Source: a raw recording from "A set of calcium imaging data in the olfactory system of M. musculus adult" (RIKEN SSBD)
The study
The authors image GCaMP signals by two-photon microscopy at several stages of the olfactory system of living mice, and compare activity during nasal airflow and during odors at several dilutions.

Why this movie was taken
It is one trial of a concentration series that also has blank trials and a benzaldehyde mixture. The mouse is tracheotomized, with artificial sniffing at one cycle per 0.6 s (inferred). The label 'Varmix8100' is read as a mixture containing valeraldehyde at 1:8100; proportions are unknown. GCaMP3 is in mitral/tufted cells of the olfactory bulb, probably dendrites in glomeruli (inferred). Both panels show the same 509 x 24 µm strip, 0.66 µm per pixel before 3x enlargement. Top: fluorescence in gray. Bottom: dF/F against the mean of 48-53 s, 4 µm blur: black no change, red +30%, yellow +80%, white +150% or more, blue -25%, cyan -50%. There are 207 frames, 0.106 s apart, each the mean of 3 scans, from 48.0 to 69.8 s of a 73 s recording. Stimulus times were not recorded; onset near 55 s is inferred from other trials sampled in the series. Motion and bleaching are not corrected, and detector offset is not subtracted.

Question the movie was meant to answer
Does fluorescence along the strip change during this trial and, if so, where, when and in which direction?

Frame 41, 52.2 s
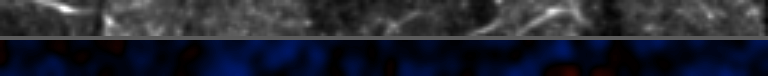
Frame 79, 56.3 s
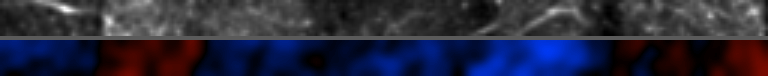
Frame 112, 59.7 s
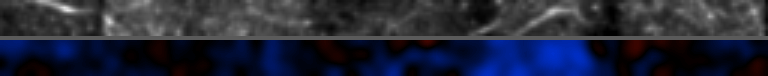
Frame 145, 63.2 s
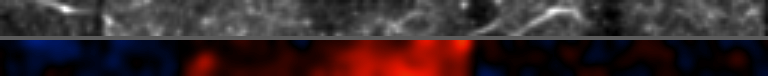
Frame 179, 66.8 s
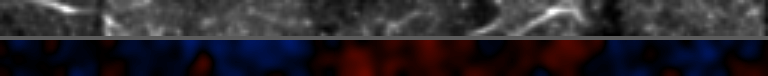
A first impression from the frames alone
A very dilute mixture appears to silence airflow-driven activity in selected glomeruli. Seen: between about 55.2 and 56.0 s the arch falls to about 20% below baseline and its 0.6 s rhythm shrinks, while at 56.3 s the nearer half of the patch and the far end still rise with the shared cycle. The boundaries are sharp and stable. Established from other work: airflow can activate olfactory sensory neurons mechanically through the same signalling cascade odors use, and odorants can act as antagonists or inverse agonists. Inference: losing level and rhythm together fits reduced receptor drive, so the sniff rhythm may serve as a built-in probe of receptor input. Lateral or presynaptic inhibition could do the same.

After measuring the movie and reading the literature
Dilute odor mixture suppresses some smell-circuit glomeruli
In one mouse, a highly diluted odor mixture dims one glomerulus-like patch of the smell circuit by about a quarter while some neighbours keep their level, but this is a known kind of odor-evoked suppression and the movie cannot show whether the sensory receptors caused it.

What cannot be tested comes first. There are no sensory-axon, glutamate or drug data for this strip, and if file numbers give recording order, the only blank precedes every odor and cannot exclude carry-over. The mechanism and the true dose are therefore open.

What is seen: the strip crosses several glomerulus-like territories, all pulsing at the 0.6 s artificial sniff. At the inferred odor onset, the territory holding the arched dendrite dims by 22.5%, beyond all 170 sham steps, and recovers near 61.6 s. A neighbouring dim zone steps down 22%. The far half of the patch dips only marginally beyond sham and recovers within 3-5 s; the near half and far end keep their level, although their rhythm also falls 24% and 14%. Motion and focus are unlikely causes. Against a clean step, the arch was already sagging, and it keeps about two thirds of its rhythm.

Counting all odor trials, one per condition in the same mouse, the arch step exceeds sham in 3 of 4 and the dim-zone step in 4 of 4. The exception is 1:100 benzaldehyde mixture, where the arch dips briefly and then brightens. The one blank shows neither step, but both patch halves step down 8% and a flash occurs at 61.6 s, so switching alone affects some regions.

The first reader took joint loss of level and rhythm as a sign of reduced receptor drive. In the blank the two co-vary spontaneously (r 0.84), so that is not a test. A second check, phase, points elsewhere: the rhythm is delayed in the arch by 21-41 degrees and in the dim zone by 72-116 degrees in 4 of 4 odor trials, outside the blank's sham range. In the dim zone, 9 of 9 brightness-matched windows have weaker rhythm than any of 104 control windows; the other 23 could not be matched. Scaling down one airflow drive would not delay it. Circuit inhibition, or a later odor component partly cancelling the airflow one, could (inference).

This is a known kind of response. The nearest paper opened, PMC8578712, shows suppressed mitral/tufted glomeruli that survive GABA-B block and vanish with ionotropic glutamate block. PMC8059884 instead links suppression to reduced glutamate, which weighs against my preference. PMC11908152 reports suppressed classes across concentrations.

The probable source, Iwata et al. 2017, was unreadable; since it concerns airflow phase coding, the delays may be its subject. Verdict: real suppression of a known kind, with receptor origin undetermined.

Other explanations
1. Receptor antagonism or inverse agonism (the reader's reading): about 20%. For: sharp borders, scaled rhythm in the arch, similar effect at three dilutions. Against: phase delays; joint loss of level and rhythm also occurs spontaneously in the blank (r 0.84 in the arch), so it is no test.
2. GABA-B/D2 presynaptic inhibition: about 10%; GABA-B block spared suppression in PMC8578712; D2 untested.
3. Valve, solvent or flow change: about 5% for arch and dim zone (absent there in 1 of 1 blank), but it plausibly contributes to the far patch: the blank steps -8% in both patch halves and has a one-cycle flash at 61.6 s.
4. Spontaneous drift: about 3% for the step, but it contributes: pre-onset sag here, and the arch drifts to -16% late in the blank.
5. Motion or focus: under 3%.
6. Carry-over: file numbers run blank 23, benzaldehyde 1:100 24, valeraldehyde 1:100 29, 1:2700 32, 1:8100 33. If this is recording order, the blank precedes the odors and cannot control for it; the true dose may exceed 1:8100. This concerns dose, not whether suppression occurs.

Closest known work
Nearest opened: PMC8578712 (passages). Same: odor-suppressed mitral/tufted glomeruli by two-photon GCaMP under artificial inhalation in anesthetized mice; adds pharmacology. Differs: no 1:100 to 1:8100 series and no airflow-rhythm phase in the passages read.
PMC8059884 (opened, passages): suppression in calcium and glutamate together; tonic responses without respiratory coupling.
PMC11908152 (opened, passages; preprint): concentration series with suppressed and suppressed-then-excited glomeruli; awake mice.
PMC6597857 (opened, passages): inhalation-linked suppression at 0.25 Hz; clean-air responses.
PMC7335155 (opened, passages): receptor-neuron antagonism, not mitral/tufted.
PMC13116878 (opened, passages): basal activity partly airflow-driven; odor-inhibited glomeruli cited.
PMC6474342 (Economo 2016) and PMC7443284 (Xu 2020): not in the open collection.
Left as new: at most the level-matched rhythm loss with delay in the dim zone of this one mouse.

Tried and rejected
Motion and focus; detector offset; spontaneous fluctuation, by sham windows.
Averaging: frames are means of 3 scans (0.106 s, about 5.7 samples per cycle), the same before and during odor, so frame averaging cannot create the change; sniff frequency in the near patch is stable (1.674 to 1.672 Hz) and the second harmonic does not grow (0.025 to 0.013), so the rhythm was not moved to another rate. Averaging across cells with different phases remains possible; six sub-strips each show the loss. The 48-69.8 s excerpt hides longer drift. The 48-53 s display baseline is not used in my measures. Gray-panel smoothing does not act as a step in time.
Measurements against my own first reading: the dim-zone ratio 0.46-0.54 partly extrapolated beyond control brightness, so I replaced it with matched windows. 'Arch rhythm is explained by level' holds here but not at 1:100 valeraldehyde, where 6 of 6 matched windows fall below every control window. Best-fit dim-zone frequency during odor drifts (1.592 against 1.676 Hz), so phase there is not constant.
Searches 31 and 32 were refused, so offset rebound and sniff uncoupling were not fully searched.

